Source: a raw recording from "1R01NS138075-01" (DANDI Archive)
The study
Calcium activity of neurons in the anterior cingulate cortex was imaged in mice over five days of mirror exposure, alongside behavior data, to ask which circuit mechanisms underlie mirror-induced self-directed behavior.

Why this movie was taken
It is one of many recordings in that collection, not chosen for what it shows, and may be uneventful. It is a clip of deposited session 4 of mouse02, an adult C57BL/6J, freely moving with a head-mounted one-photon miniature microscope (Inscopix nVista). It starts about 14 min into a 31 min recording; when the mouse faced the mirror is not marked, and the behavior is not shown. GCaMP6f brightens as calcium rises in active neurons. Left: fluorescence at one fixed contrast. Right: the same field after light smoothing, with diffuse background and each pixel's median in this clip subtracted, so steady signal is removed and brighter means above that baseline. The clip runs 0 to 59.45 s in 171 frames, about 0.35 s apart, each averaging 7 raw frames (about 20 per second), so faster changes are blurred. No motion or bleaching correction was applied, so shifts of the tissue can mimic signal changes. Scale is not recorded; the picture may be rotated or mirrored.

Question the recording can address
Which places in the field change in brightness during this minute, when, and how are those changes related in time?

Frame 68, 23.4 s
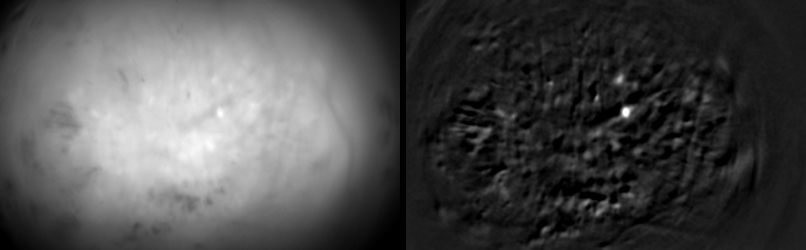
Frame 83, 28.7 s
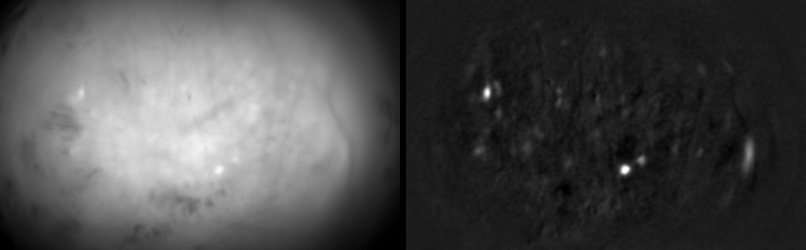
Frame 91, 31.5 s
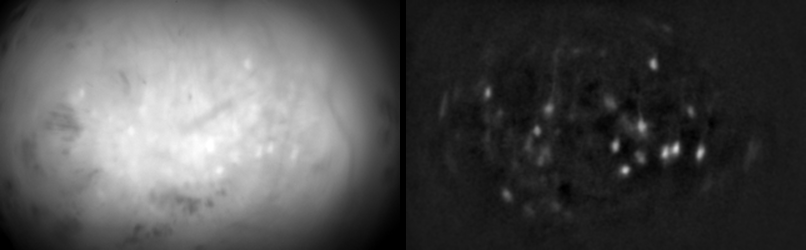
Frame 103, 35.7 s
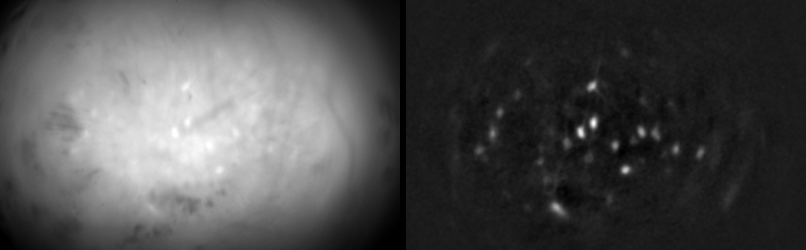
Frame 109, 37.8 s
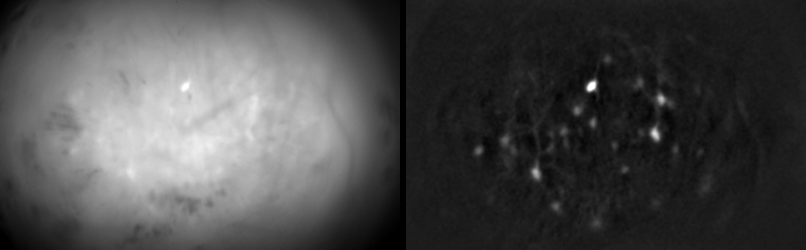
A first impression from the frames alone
A neuron falls below its own median for about ten seconds: a possible sustained pause, visible as a dark soma. Seen: a compact dark patch holds one position from about 25.2 to 35.7 s. It coincides, within a small part of a soma width, with the lower-central source bright at 4.9 and 11.9 to 12.2 s and again at 50.7 to 57.7 s. The patch persists while vessel relief comes and goes and is gone by about 37 s. A similar dark spot is there at 0.0 s. Established: each pixel's median is subtracted, so a cell active for about half the clip or more looks dark when it stops. Inference: this neuron is tonically active and pauses for long periods, possibly through inhibition or loss of drive. The notes followed only increases. An event detector that looks for positive transients would miss such pauses. Nearby vessels, focus change and background subtraction around active neighbours remain alternatives.

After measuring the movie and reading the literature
Dark neuron is silent, shown against raised baseline
The dark spot is a real brain cell that stopped brightening for about 16 seconds; it looks darker than normal mainly because the picture was zeroed to the cell's own middle brightness, which its frequent activity had raised.

What cannot be tested comes first: there is one cell and one silent interval, without behaviour, spikes or the full session. Two stable levels, inhibition and loss of drive are therefore untested.

The dark spot itself is real and belongs to a neuron. At (188,159) a compact patch lies below the median through frames 73-103. In unsubtracted, registered fluorescence, soma minus surround is flat near -7.3 raw units against a median of +0.9, noise 1.1. Its shape matches the cell's bright shape (r = 0.976; random-site 95th percentile 0.82) and not static dark structure (r = 0.09). Absolute soma brightness alone does not show the patch ending (430.9 then 430.0); local background removal is needed.

The meaning is mostly ordinary. The cell gives calcium events near 5, 11.5, 37, 46, 50-52 and 57 s. After 11.5 s it decays to a floor reached by about 20 s and held to 36 s. The floor is close to that of the first two seconds, exactly so with some backgrounds and within 5-7 units with others. Events and tails fill about half the minute, so the median sits at 16% of the range. Zeroing on the 20th percentile shrinks the patch from -7.6 to -0.5. I then injected discrete events without constant firing at 20 quiet sites: the same median display painted a patch of -5.9, against +0.4 before. So median subtraction alone can produce most of it. The reader's 25.2 s start is also display: the cell is below median from 16.4 s.

The silence is not exceptional: 42 of 108 sources have an equal or longer gap, though 21 to 58 of 108 depending on threshold; the patch depth is larger than in most (8 of 108 are deeper). There is no link to mean activity elsewhere (r = -0.06, p 0.76). Clear soma-shaped patches occur in 4 of 5 other movies, but only 11 of 30 of their deepest patches pass the shape test.

Against my reading: between bursts the signal stays above the floor (+7.5 at 38-44 s, shape match 0.76). Discrete large events explain 7.8 of the 9.3-unit median if decay takes 2.6 s, but only 4.2-4.9 if it takes 1.0-1.7 s. Sustained or small frequent firing in the active epochs thus remains possible, about 8-10%.

The record does not discuss this and no paper was found. The nearest paper opened, PMC7815594, already warns that negative deviations are missed by nonnegative analysis; nothing general is left as new. Observation confirmed with corrected timing; absence of transients supported; tonic firing with a pause not established; inhibition untested.

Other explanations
(1) Cell with a sustained firing component that switches off, about 10%: for, level stays +7.5 above floor at 38-44 s with partly soma-like shape (r 0.76), large-event models leave 3-6 units there, and the measured tau may include continued spiking; against, discrete transients, phasic-only injection nearly reproduces the patch, same floor at 0-2 s. Inhibition as cause is unmeasured. (2) Vessel or displacement, about 2%: relief at 21-25 s, but patch survives registration and r with static darkness is 0.09. (3) Over-subtraction near bright neighbours as main cause, about 3%: wider ring gives the same time course and the patch is soma-shaped; half-ring offsets differ and it may shape the 38-44 s level. (4) Focus change, below 1% (inference): deficit confined to one soma. (5) Population off period: not supported in this minute, correlation with distant sources -0.06, circular-shift p 0.76.

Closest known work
Nearest: PMC7815594 (opened at passages), 'Calcium Imaging and the Curse of Negativity': tonic firing raises the fluorescence baseline, inhibition then shows as negative deviations, and nonnegative pipelines miss it. Same: the reader's methodological point. Differs: here the negative is produced largely by a median baseline in a repeatedly active cell. Left as new: nothing beyond this one example. PMC7529241 (opened at passages): Social-OFF cells (10 of 737) in mouse insula; same imaging type and cells going quiet; differs in region and known behaviour. PMC10942583 (opened at passages): under 10% of mouse ACC neurons modulated by social interaction, most inhibited; same area; differs in behavioural alignment. PMC11017743 (opened at passages): lidocaine reveals true baseline of spontaneously active sensory neurons; differs in tissue and intervention. PMC5871355 (opened at passages): CNMF-E separates constant baseline, background and nonnegative calcium; method paper.

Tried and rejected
Registration (patch survives). Narrow and wide rings (same course). Half-rings: offsets differ strongly; all put 18-36 s below the median by 6 to 10 units, but south and north put 0-2 s lower or higher than 18-36 s by 5-7 units, so 'same floor' is good only to that margin. Baseline percentiles 5, 10, 20 (patch vanishes). Decay fits; other bursts gave tau 1.7, 3.4 and 2.6 s. Deconvolution at two taus, phasic-only models at three. Gap length at four thresholds: 21, 42, 58, 48 of 108 sources have a gap at least as long. Circular-shift population test (none). Patch finder in six movies: 28 of 50 patches in the other movies lie within 5 px of a source, only 3 of 10 in rec_16133654 and 4 of 10 in rec_16133656. Second dark patch at (212,155) is on an active source but its footprint match, 0.72, is below the 0.82 control. Cross-session cell matching unusable (r 0.74, 0.52). NOT RUN, not possible here: full 31 min session, factorization on raw 20 Hz frames, behaviour alignment, spikes.

